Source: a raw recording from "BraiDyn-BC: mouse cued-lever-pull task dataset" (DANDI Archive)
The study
25 water-restricted, head-fixed mice learned over 15 sessions to pull a lever with the right forelimb within 1 s of a tone and hold it for water. The collection links cortex-wide activity to movement and learning; mice were also imaged at rest and under anaesthesia with sensory stimulation.

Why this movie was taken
One unselected excerpt from training day 6, awake male VGluT1-Cre::Ai162 mouse, 116 days old. GCaMP6s in excitatory neurons reports population calcium, not single cells, through intact skull. Olfactory bulbs top, visual cortex bottom, left hemisphere left. Left panel: blue-excited fluorescence, fixed contrast. Right panel: blue minus violet dF/F against each pixel's 25th percentile, -3.5% (black) to +27.6% (white); some blood-flow signal remains on vessels. Nine raw frames are averaged per frame, about 0.3 s apart, 0 to 59.4 s; scale not recorded. Tones (0.2 s): 3.9, 47.2, 54.7 s (successful pull), 11.2 s (pull too short), 40.0 s (missed). Water: 4.7, 47.9, 55.4 s. Longer pulls: 4.3-6.5, 11.7-12.9, 47.5-49.3, 55.0-56.6 s; brief pulls also occur between trials. Main licking: 4.2-5.7, 11.4-12.3, 36.9-40.8, 47.4-49.8, 54.0-56.9 s.

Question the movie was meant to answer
Does activity across the dorsal cortex change around tones, pulls, licks, water or other movement, and if so where and when?

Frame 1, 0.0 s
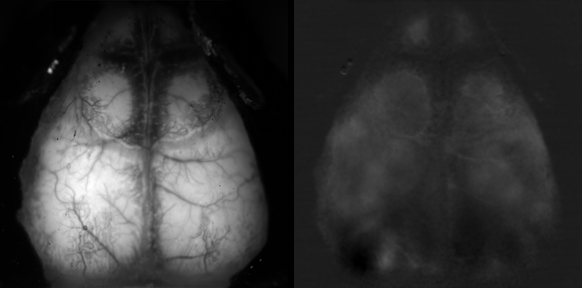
The dorsal cortex of an awake mouse lies under intact skull, with the olfactory bulbs in front, frontal motor areas behind them, then somatosensory cortex, and retrosplenial and visual cortex at the back. Excitatory (VGluT1) neurons carry GCaMP6s, so each patch reports the pooled calcium of many cells and their processes, rising with spiking and decaying over roughly a second. In other work, sensory input, movement and arousal recruit these areas together through thalamic and long-range cortical connections. Because the forelimb pathway is largely crossed, left motor cortex should help drive the right-paw pull, while licking usually engages both hemispheres. The experiment asks where and when tone, pull, lick and water add to ongoing activity.

Now, almost 4 s before the first tone, the cortex is in a quiet but not silent state. Calcium sits only about 3-4% above its low baseline in frontal and lateral sensorimotor cortex of both hemispheres and close to baseline in medial posterior cortex, with no strong pull-like focus. Both olfactory bulbs are slightly raised. In left posterior cortex, a below-baseline patch lies beside a raised one; this could be local visual-area activity, but imperfect blood-flow correction is also plausible, since vessels remain faintly visible and the patch is less low before correction.

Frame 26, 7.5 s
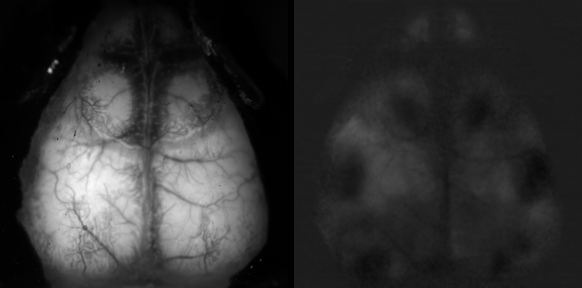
The successful trial recruits both hemispheres, but central somatosensory cortex had risen about as much before the tone. Calcium there climbed on both sides to 10-11% by 1.5 s, with frontal cortex only about half as active as later in the trial. One lick contact is recorded at 1.3 s, so a small mouth or body movement could explain it. Raised patches then appeared in posterior, probably visual, cortex by 2.4 s.

Just before the tone, cortex was nearly at baseline. Frontal and lateral cortex rises at 4.2 s as licking (4.2 s) and the pull (4.3 s) begin. The strongest site is then lateral visual cortex, which peaks on both sides at 4.8 s, around water delivery (4.7 s), and weakens by 5.4 s although licking and holding continue. Visual input or a brief network burst fits that short peak better than licking. Frontal cortex peaks at 5.1 s and the olfactory bulbs dip. At 6.3 s, after the main licking but late in the hold, frontal signal has weakened while medial somatosensory cortex, probably limb and trunk areas, stays high, perhaps through paw feedback, posture and slow calcium decay. There is no clear left bias. The midline sinus brightens with licking and pulling and is probably not neural.

Now, 1 s after release, most signal has fallen, with low patches in medial frontal and lateral cortex.

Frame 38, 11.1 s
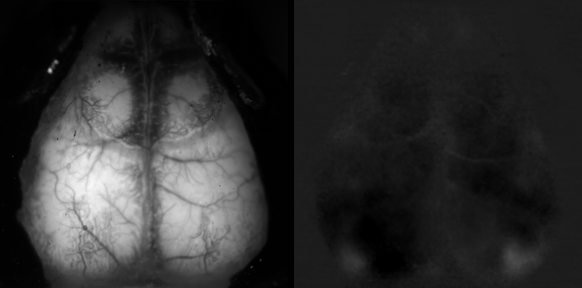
Sensorimotor cortex winds down after the trial while a posterior, probably visual, region becomes active on its own. With the paw released and no main licking, frontal and somatosensory calcium keeps falling and much of both hemispheres is below baseline by 9.3-10.5 s. Excitatory firing has probably dropped as the mouse returns to quiet wakefulness, although delayed blood-volume changes may deepen the dip. The raised olfactory bulb signal has mostly faded by 8.4 s.

A focus in left posterolateral cortex emerges at 8.1 s, peaks at about 12% at 9.0 s, drops by 9.6 s, returns at half that height at 9.9-10.2 s and then fades. Its right counterpart, clear by 8.7 s, stays at a steady 3-5% and is the stronger one now. These mirrored sites with different time courses favour local neural activity over a blood-flow error, and the second left rise points to renewed firing rather than decay alone. Visual input or spontaneous activity could drive them; no pull or lick is recorded between release and now.

Around the second tone, cortex shows no clear tone response yet. The faint vessels on the right are probably residual blood-flow signal.

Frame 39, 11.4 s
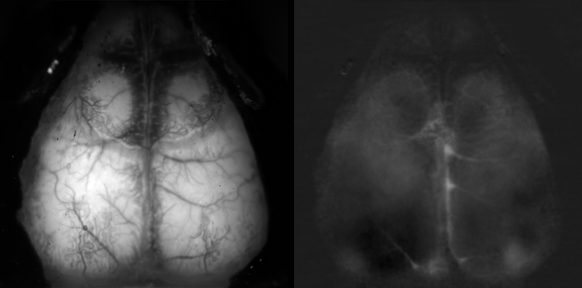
The cortex shifts abruptly from its quiet state into a broad sensorimotor activation just after the second tone (11.2 s). Within one frame step, excitatory population calcium rises by about 4-6 percentage points in lateral frontal and somatosensory cortex of both hemispheres, marginally more in left somatosensory cortex, while the medial frontal patches lag. The small left bias fits preparation or movement of the right paw, but is too weak to assign to the limb. A momentary lever pull is recorded with the tone itself at 11.2 s, licking starts about now and the longer pull follows at about 11.7 s, so tone-evoked arousal, movement and licking cannot be separated; spread over many areas argues against a purely auditory response.

The midline sinus and its draining veins brighten just as fast. Activity-driven vessel dilation usually takes longer, so a movement-related shift or venous pressure change is more likely than neural firing there.

The right posterior focus persists, the left one is faint, and neighbouring left posterior cortex stays below baseline, so this recruitment is not uniform.

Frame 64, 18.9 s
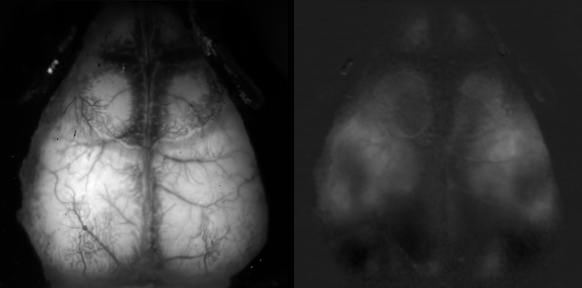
The cortex completes the failed trial's activation, falls quiet, then reactivates around brief lever pulls. At 12.6 s, late in the long pull, excitatory calcium is high across frontal, somatosensory and posterior cortex of both hemispheres, so this broad recruitment does not need water. The right somatosensory side is now slightly stronger, which weakens the earlier reading of a left bias as right-paw preparation. By 13.8 s frontal signal has fallen while medial somatosensory cortex stays raised, as after the first pull, fitting paw feedback plus slow indicator decay. The midline vessel signal is also gone.

By 15.0-16.5 s most cortex is at or below baseline, with only small lateral and posterior patches. Somatosensory cortex then rises on both sides in two steps that match the lever record: a small one (about 2%) after a momentary pull at 16.8 s, and a larger one (about 7% centrally at 18.6 s, roughly two thirds of the failed trial's peak) with a pull at 17.8-18.0 s. Central cortex has begun to fall now while the right anterior part peaks. The olfactory bulbs are raised and posterior, probably visual, cortex is low. Paw movement with its feedback is the likeliest driver, and accompanying whisking or sniffing could add to it.

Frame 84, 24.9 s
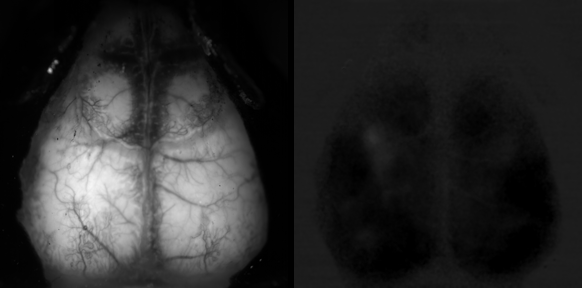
The cortex settles into quiet wakefulness broken by small bouts, of which the somatosensory ones follow brief lever pulls. The strong somatosensory calcium and the raised olfactory bulb signal have mostly gone by 19.8 s, so the driving firing must have stopped soon after the 18.0 s release.

Central and forelimb somatosensory cortex rises weakly on both sides, by about 4 percentage points, within 0.3-0.6 s of momentary pulls at 21.1 s and 23.4 s, and has faded about 1 s later. Even a very short movement of one paw is thus accompanied by activity in both hemispheres, through posture, bilateral feedback or callosal spread.

Posterior, probably visual, cortex behaves differently. The left is raised at 19.8-20.4 s and again at 22.5-23.7 s, before and across the second pull, while the right is raised only briefly at 21.6 s. This favours local spontaneous or visually driven activity there over one global arousal signal.

Now most of both hemispheres is below baseline, perhaps deepened by blood-volume error, but a focus remains in left anterior somatosensory cortex, probably near the forelimb area. It outlasts the last recorded pull by 1.5 s, so slower decay on that side or a paw movement too small for the lever could explain it.

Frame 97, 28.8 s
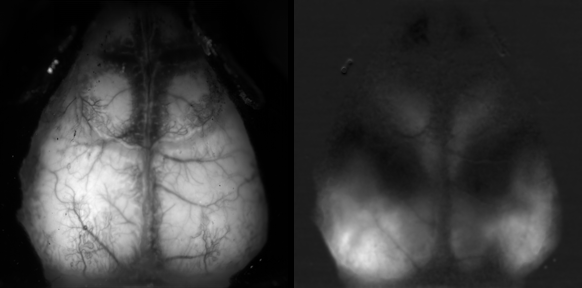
The posterior cortex of both hemispheres abruptly becomes strongly active, ending several seconds of small regional bouts. Retrosplenial and medial visual cortex climbed back towards baseline at 25.2-25.5 s. Somatosensory cortex rose weakly on both sides at 26.4-26.7 s, just after a momentary lever pull at 26.1 s, and faded from 27.0 s, leaving only small left posterior foci.

Within 0.6 s, calcium now surges across visual and posterolateral cortex, probably reaching auditory areas, to about 20% on the left and 12% on the right. Medial frontal and midline retrosplenial cortex rise more weakly, while central somatosensory cortex stays low and the olfactory bulbs dip slightly. This differs from the earlier sensorimotor activations, and no pull has been recorded for more than 2 s, so it is probably not a pull or whisking bout.

In other work, visual, retrosplenial and medial frontal areas are strongly interconnected and often co-active. An unlisted light or sound, or a spontaneous network event, could recruit them; no tone or lick is recorded here and body movement is below the session average. Resting recordings of this mouse show bursts with a very similar map, which favours a spontaneous event. The speed and sparing of neighbouring areas favour neural firing over blood flow.

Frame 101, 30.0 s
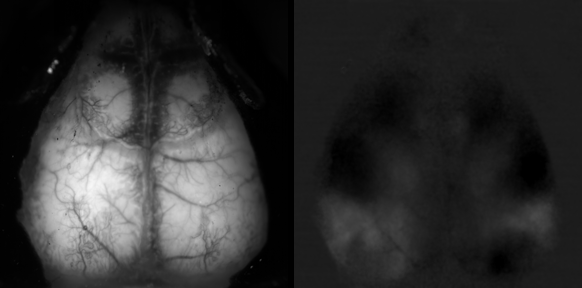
The posterior network event peaks and then collapses within about a second, so it was probably a short synchronous burst of firing rather than a sustained state. At 29.1 s visual and posterolateral calcium is at its highest on both sides, and medial frontal and retrosplenial cortex have roughly doubled since 28.8 s, when visual cortex was already at four fifths of its peak. Their later strengthening fits spread along known visual-retrosplenial-frontal connections, though shared thalamic or arousal input could do the same.

A mirrored pair of patches in central somatosensory cortex stays 1-1.5% below baseline through the peak. They were already that low before the burst and their uncorrected fluorescence does not fall, so they look left out of the event rather than switched off by it. They rise above baseline at 29.4-29.7 s, just after a momentary lever pull at 29.3 s, which probably drives that rise. The burst began about half a second before this pull and so is not its consequence.

Decline over 0.9 s is compatible with GCaMP6s decay once firing stops. Now only weak left posterior and right posterolateral activity remains, while lateral somatosensory, frontal and a right posterior patch fall below baseline. Delayed blood-volume error may contribute, but the more active left visual cortex shows no matching dip, so reduced local firing is also plausible.

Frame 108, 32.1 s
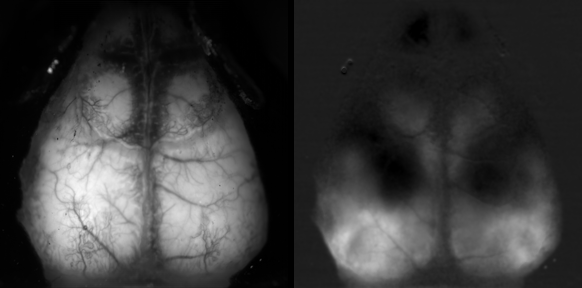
The posterior network fires again about 3 s after its previous burst, with nearly the same map, which favours a recurring circuit pattern over a one-off. First the cortex sinks: lateral somatosensory calcium deepens below baseline, especially on the left, and by 31.2 s both visual cortices have low patches. That delayed left dip makes blood-volume error after the first burst more plausible than I argued.

Left visual and posterolateral cortex then surges by 31.5 s. The right follows mostly over the next 0.6 s, and medial frontal and retrosplenial cortex strengthen alongside. Callosal spread or unequal shared drive could explain the lag. The low visual patches fill last, so surrounding areas, perhaps higher visual ones, may lead.

Central somatosensory cortex is low again, about 3% below baseline on the left and 1-2% on the right, but it reached most of that depth before the surge and its uncorrected fluorescence stays near baseline. Withdrawn excitation there is possible, as is a small blood-flow correction error. The olfactory bulbs dip by 30.6 s, before the surge; a breathing or arousal change could precede both.

No tone, pull or lick is recorded near this burst and body movement is among the lowest of the clip. In resting recordings of this mouse, bursts with this map also recur at intervals of one to three seconds, so the pattern needs no task.

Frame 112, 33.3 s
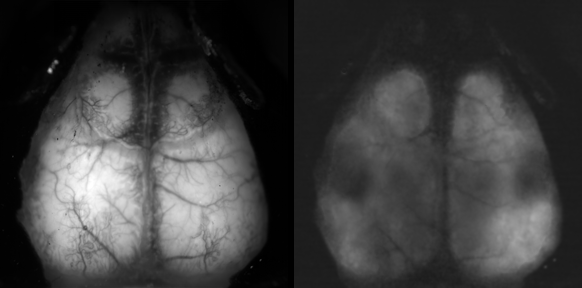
The cortex shifts from the posterior burst to a frontal-sensorimotor pattern within about 0.6 s, around a brief lever pull at 32.9-33.2 s. Visual and posterolateral calcium holds until 32.4 s, then drops by 32.7 s as anterior frontal cortex rises on both sides; that step spans the start of the pull, so preparation or the movement itself could drive it. By 33.0 s frontal activity is strong, at about the height reached in the first two trials, and central somatosensory cortex has climbed out of its dip. That recovery again accompanies both the posterior decline and a pull, so paw movement and feedback explain it at least as well as an alternation between the two territories. The olfactory bulbs recover too.

Lateral somatosensory patches stay near baseline on both sides at 33.0 s, showing that recruitment remains selective, whereas lateral visual cortex rebounds briefly on both sides with the pull.

Right posterolateral cortex now stays strongly active while the left fades. Decay alone should not favour the initially weaker side, so firing there probably continues or resumes.

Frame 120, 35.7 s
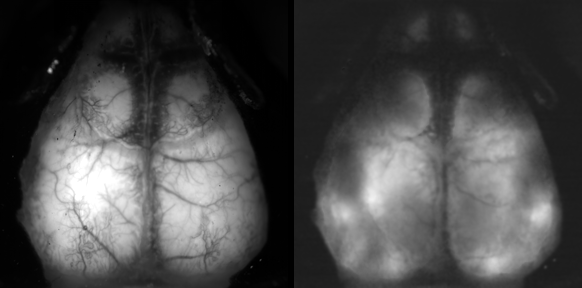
The cortex hands activity from frontal areas to central somatosensory cortex and sustains it there through a bout of brief pulls and body movement. Frontal and left visual calcium fades by 34.2 s, leaving mirrored lateral posterior foci, probably near auditory cortex. Central somatosensory cortex, probably limb and trunk areas, begins rising on both sides at 34.2-34.5 s, just before a pull at 34.6-34.8 s, and keeps climbing through another at 35.5 s. It is at about 22% on the left and 17% on the right now, strongest at its left posterolateral edge. The load sensor shows about twice the average movement from 34 to 36 s, so limb and postural feedback is the likely continuing drive behind a build-up of about 1.5 s that is slower than the posterior bursts. The lead on the lever suggests that other movement began first.

Visual cortex rejoins with mirrored posterior foci by 35.4 s, even where the left had fallen to about baseline at 34.2-34.5 s. Central and posterior areas are thus active together, so their alternation is not obligatory. The olfactory bulbs also rise, as at 18.9 s, which would fit sniffing.

Anterolateral frontal cortex stays low and lateral somatosensory cortex recovers only partly, arguing against uniform arousal.

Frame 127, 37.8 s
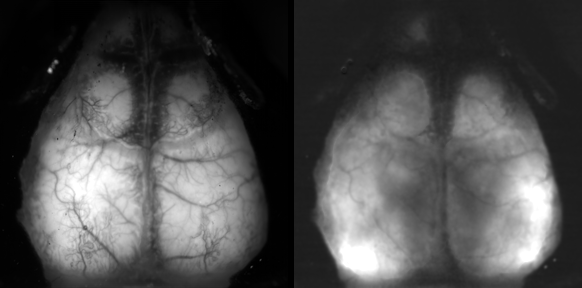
The cortex extends its activity outward, from central somatosensory areas to the lateral and posterolateral margins, around the start of uncued licking at 36.9 s. Central calcium peaks at 35.7-36.0 s and drops to about 13% by 36.6 s, before licking, so the limb drive of the pulls probably weakened. It then holds near 14% on both sides until now, and body movement remains high, so that drive did not end. Lateral somatosensory cortex meanwhile fills in on both sides and frontal cortex rises gently. Both fit orofacial drive before and during licking, since in other work face and mouth areas lie laterally.

Licking explains the strongest sites less well. From 37.2 s, right posterolateral cortex, probably auditory and lateral visual, strengthens as a long strip, while a compact left posterior focus, probably lateral visual, surges by 37.5 s and exceeds the display range now. Unlisted sensory input or arousal could add to this.

Retrosplenial cortex falls from about 10% to 5% by 36.9 s but stays above baseline, while visual cortex climbs, unlike in the earlier posterior bursts, so this is a different network pattern. The olfactory bulbs fade by 36.9-37.2 s; only the left recovers.

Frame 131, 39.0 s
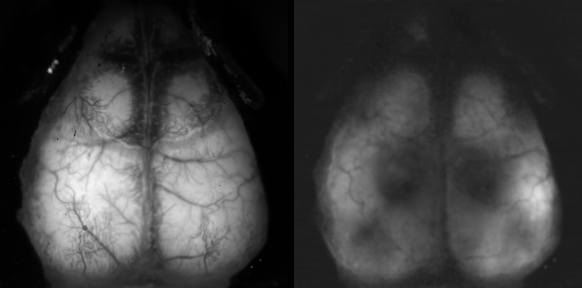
The posterior cortex fires one more short, bilateral burst during continuing licking, then quietens. The left posterior focus is already fading by 38.1 s, but at 38.4 s visual and posterolateral calcium surges again on both sides, now broader and strongest on the right. It drops within 0.6 s, leaving a right posterolateral remnant, probably near auditory cortex, and a low patch just in front of the earlier left focus. Since listed licking runs until 40.8 s, licking alone cannot explain this burst; recurring network activity or unlisted sensory input could.

Lateral somatosensory and frontal cortex fade more slowly and stay modestly raised, which fits ongoing orofacial drive.

Central somatosensory cortex sinks towards baseline as mirrored patches from 38.4 s. It keeps falling after the posterior peak, unlike after the 29 s burst, so simple alternation explains it poorly. Reduced limb and trunk drive during licking is plausible, with delayed blood-volume error from its activation at about 36 s perhaps contributing.

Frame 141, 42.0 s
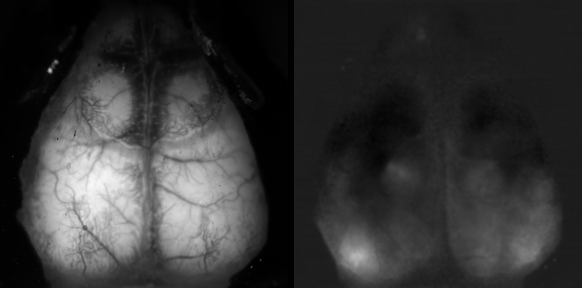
The cortex responds clearly around the missed tone at 40.0 s, although no pull follows. Both lateral visual foci have been present since 39.3 s and weaken on the left at 39.6 s. In the step spanning the tone, visual cortex surges on both sides (left about 4 to 17%, right 12 to 16%), with much the same pattern of change as the untriggered burst near 29 s. A tone response is possible, but so is another recurring burst that happened to coincide.

In the next step, frontal and lateral somatosensory calcium jumps on both sides, from about 4-5% to 8-9% in frontal cortex. This equals or exceeds the frontal level of the first two trials, and the step is as large as those after the tones at 3.9 and 11.2 s. Licking was already under way and no pull is recorded, so tone-evoked arousal or preparation is a good candidate, in a single trial. The rise fades by 41.4 s and is below baseline now, which fits the end of licking (40.8 s), with blood-volume error perhaps deepening the drop.

The left lateral visual focus weakens at 40.5 s, then peaks at 41.4 s after licking, so tone or licking alone cannot explain it.

A compact left central somatosensory focus, faint at 39.6 s, persists from 40.5 s while its surroundings fall. Continuing limb input, perhaps from the right side, is plausible; the right counterpart is weaker and later.

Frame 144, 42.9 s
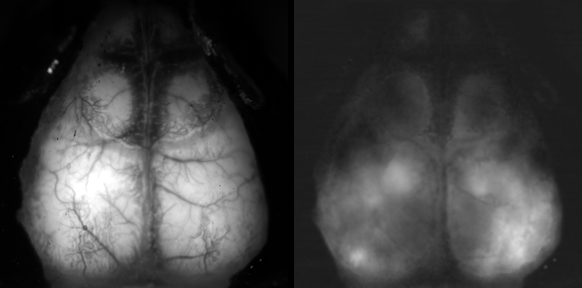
The cortex re-engages with a brief lever pull at 42.2-42.4 s, this time through limb-related and posterolateral areas rather than the frontal and orofacial ones. The left central somatosensory focus strengthens and its right counterpart joins in the step that spans the pull, from about 1% to 6-7% on both sides by 42.3 s. Both keep rising equally and spread laterally by 42.9 s, so the earlier idea of right-limb input alone now looks weaker; the right-paw pull is probably part of a bilateral posture or limb movement, which the raised load-sensor signal from 42 to 44 s supports.

Right posterolateral cortex, probably auditory and lateral visual, climbs steadily to become the strongest site, which points to continuing firing. The left lateral visual focus instead weakens by 42.3 s and recovers only slightly, so the two sides are partly independent. Retrosplenial and medial visual cortex rise little after 42.3 s, unlike in the posterior bursts near 29 and 32 s.

Frontal cortex climbs out of its dip, mainly along its medial edge, while anterior lateral somatosensory cortex recovers last, consistent with little orofacial drive.

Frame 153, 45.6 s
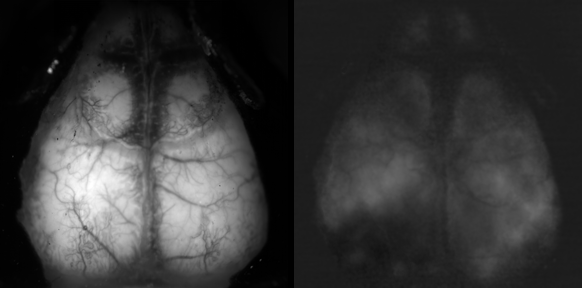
The cortex shifts its activity from posterolateral to somatosensory areas, then quietens about 1.6 s before the next tone. Right posterolateral cortex peaks near 43.2 s, while central somatosensory calcium keeps climbing on both sides to about 20% at 43.8-44.1 s. By 43.8-44.4 s the left focus has merged into a band reaching lateral cortex, probably from limb and trunk areas into posterior barrel cortex, with a weaker counterpart on the right. The lever was released at 42.4 s, so this growth reflects further body movement, as the load sensor indicates, rather than the pull alone. The olfactory bulbs are raised with it, as they were at 18.9 and 35.4 s, but peak only at 45.0 s while somatosensory cortex is already fading. This repeated pairing supports a sniffing, whisking and body-movement bout, with sniffing perhaps outlasting the movement.

Left visual cortex instead declines steadily from 43.2 s and is at baseline by 45.3-45.6 s, just behind the active band, while right visual cortex stays raised at 4-9%. The left has probably only lost its drive; it does not sink clearly below its resting level.

The active areas fade together from 44.7 s, compatible with GCaMP6s decay after the shared drive ends.

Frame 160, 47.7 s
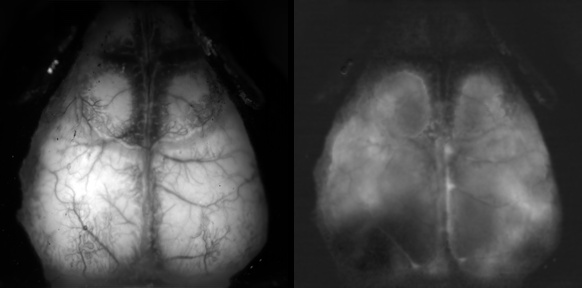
The cortex enters a frontal and orofacial sensorimotor state before the tone, then strengthens it as the mouse licks and pulls. Frontal and lateral somatosensory calcium starts rising on both sides by 46.2 s and is clearly raised by 46.8 s. A short lick bout recorded at 46.4-46.7 s, before the 47.2 s tone, explains most of this rise; its earliest part fits licking preparation, whisking or anticipation. The map resembles that at 11.4 s, including lagging medial frontal patches, which weakens a tone-specific explanation for that pattern.

Central somatosensory cortex stays at about 10-11% on both sides through the tone, then steps up to 12-14% at 47.7 s, just after licking (47.4 s) and the pull (47.5 s) begin. Limb drive is plausible, but both sides rise, at about the time water arrives.

Right posterolateral cortex stays active, strongest near 47.1 s, while left visual cortex remains 1-2% below baseline after correction. Its uncorrected fluorescence is at or slightly above baseline, so inactivity is a safer reading than suppression. The midline sinus signal flickers at 46.5-46.8 s with the first licks and jumps at 47.4 s with the second bout, supporting a movement or venous-pressure origin.

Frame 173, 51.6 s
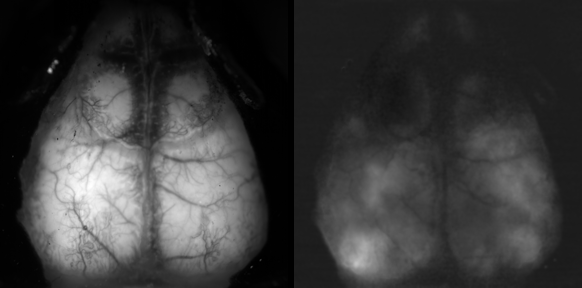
The cortex passes from orofacial-frontal to limb-trunk drive as the rewarded trial ends, then visual areas rebound. Anterolateral frontal and lateral somatosensory calcium is strongest at 48.3 s, just after water, with a left frontal focus; licking and reward-related drive could both contribute. A compact left anterior somatosensory spot, probably near the forelimb area, sharpens through the hold and stands out most at 49.2-49.5 s, around release (49.3 s), with a weaker right counterpart. It is a better candidate for right-paw hold or release feedback than the broad rise.

Central somatosensory cortex then climbs on both sides, peaking at 18-19% at 50.4-50.7 s, over a second after release. Slow decay from the pull cannot explain this later rise; paw return, posture or grooming-like movement could, and body movement is twice the average at 48-50 s. The olfactory bulbs are also raised from 48.9 s.

Visual cortex is at its lowest on the left at 49.8-50.1 s, where uncorrected fluorescence is also below baseline, and the right lateral part joins that dip. The left then recovers by 50.4 s and forms an intense posterolateral focus by 51.0 s, with a weaker right counterpart clear now. Release from brief suppression or new visual input is plausible. Left frontal cortex has sunk below baseline.

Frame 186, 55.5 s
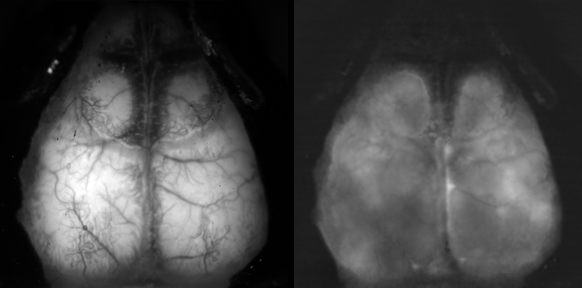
The cortex quietens, then enters another bilateral frontal-sensorimotor state with licking, before the tone and pull. Central and frontal calcium collapses by 52.2-52.8 s as the post-trial drive ends. Mirrored lateral somatosensory patches grow by 53.4 s while central cortex sits low, perhaps from whisker or face input, and the posterolateral visual foci linger.

Frontal and somatosensory calcium begins rising at 53.7 s, just before or as licking starts (54.0 s), and by 54.3 s it has spread across frontal and lateral somatosensory cortex on both sides. The 54.7 s tone cannot have started this; licking and its preparation, anticipation or arousal are likelier. A second step at 54.9 s follows the tone and precedes the pull (55.0 s) by a fraction of a second, so tone and preparation could add to it. The midline sinus brightens too, before the pull, so pulling is not required for that vessel signal.

Left central somatosensory cortex strengthens by 54.9 s, but the right is stronger now, just after water, so right-paw drive alone explains the map poorly. Left visual cortex dips briefly to about 2-3% at 54.9 s and is back by 55.2 s. It stays above baseline, unlike before the previous pull, so this is a loss of activity rather than a repeat of that low state.

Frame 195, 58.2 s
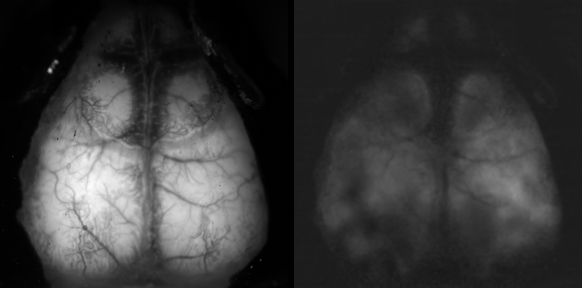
The cortex again passes from frontal-orofacial to limb-trunk activity as the rewarded pull ends, then quietens. Anterolateral frontal calcium is strongest on both sides at 55.8-56.4 s, during licking and hold, and weakens by 57.0 s. Right central somatosensory cortex is already near its peak at 55.8 s, less than a second into the hold, and stays at 16-19% until 57.9 s; the left holds at 11% and peaks only at 57.3 s, after release (56.6 s). Paw return alone therefore cannot start this phase, though it may add to the left side; hold feedback or posture is plausible, and body movement is the highest of the clip at 56-58 s. The right side is stronger, including anterior somatosensory cortex, so the compact left spot of the previous pull is not a consistent right-paw signature.

A left lateral visual focus re-emerges by 56.4 s, earlier relative to release than last time, and fades from 57.3 s. The midline sinus signal disappears by 57.3 s, after pulling and licking end, supporting its movement-linked origin.

Most cortical calcium falls between 57.6 and 58.2 s, compatible with indicator decay once firing drops. Right somatosensory and posterolateral cortex remain raised, while the olfactory bulbs are slightly raised, perhaps with sniffing.

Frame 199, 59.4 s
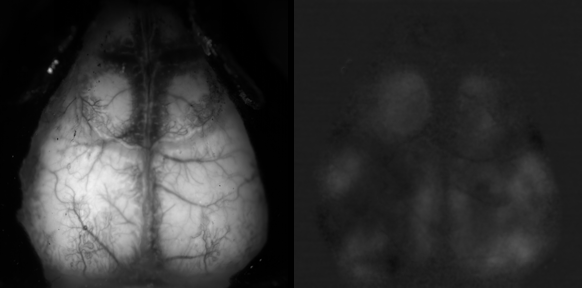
The cortex leaves its limb-trunk phase for a weak midline, posterior and then frontal pattern, with no listed task event. Central somatosensory calcium fades on both sides by 59.1 s and the olfactory bulb rise is gone, which fits the end of body movement or sniffing. Mirrored strips beside the midline, probably retrosplenial cortex, stand out from 58.5 s and persist, so they probably keep some drive while their neighbours quieten.

Anterolateral frontal and lateral somatosensory cortex sinks below baseline on both sides, deepest at 59.1 s, about 2 s after licking ended. A similar dip followed licking at 42.0 s, so lost orofacial drive plus delayed blood-volume error is plausible. The left dip largely disappears within 0.3 s as frontal cortex rises on both sides, too fast for blood volume alone; resumed firing is likelier.

The left lateral somatosensory focus and right posterolateral visual cortex also strengthen now. The cortex thus begins another regional bout, probably spontaneous or linked to unlisted movement.

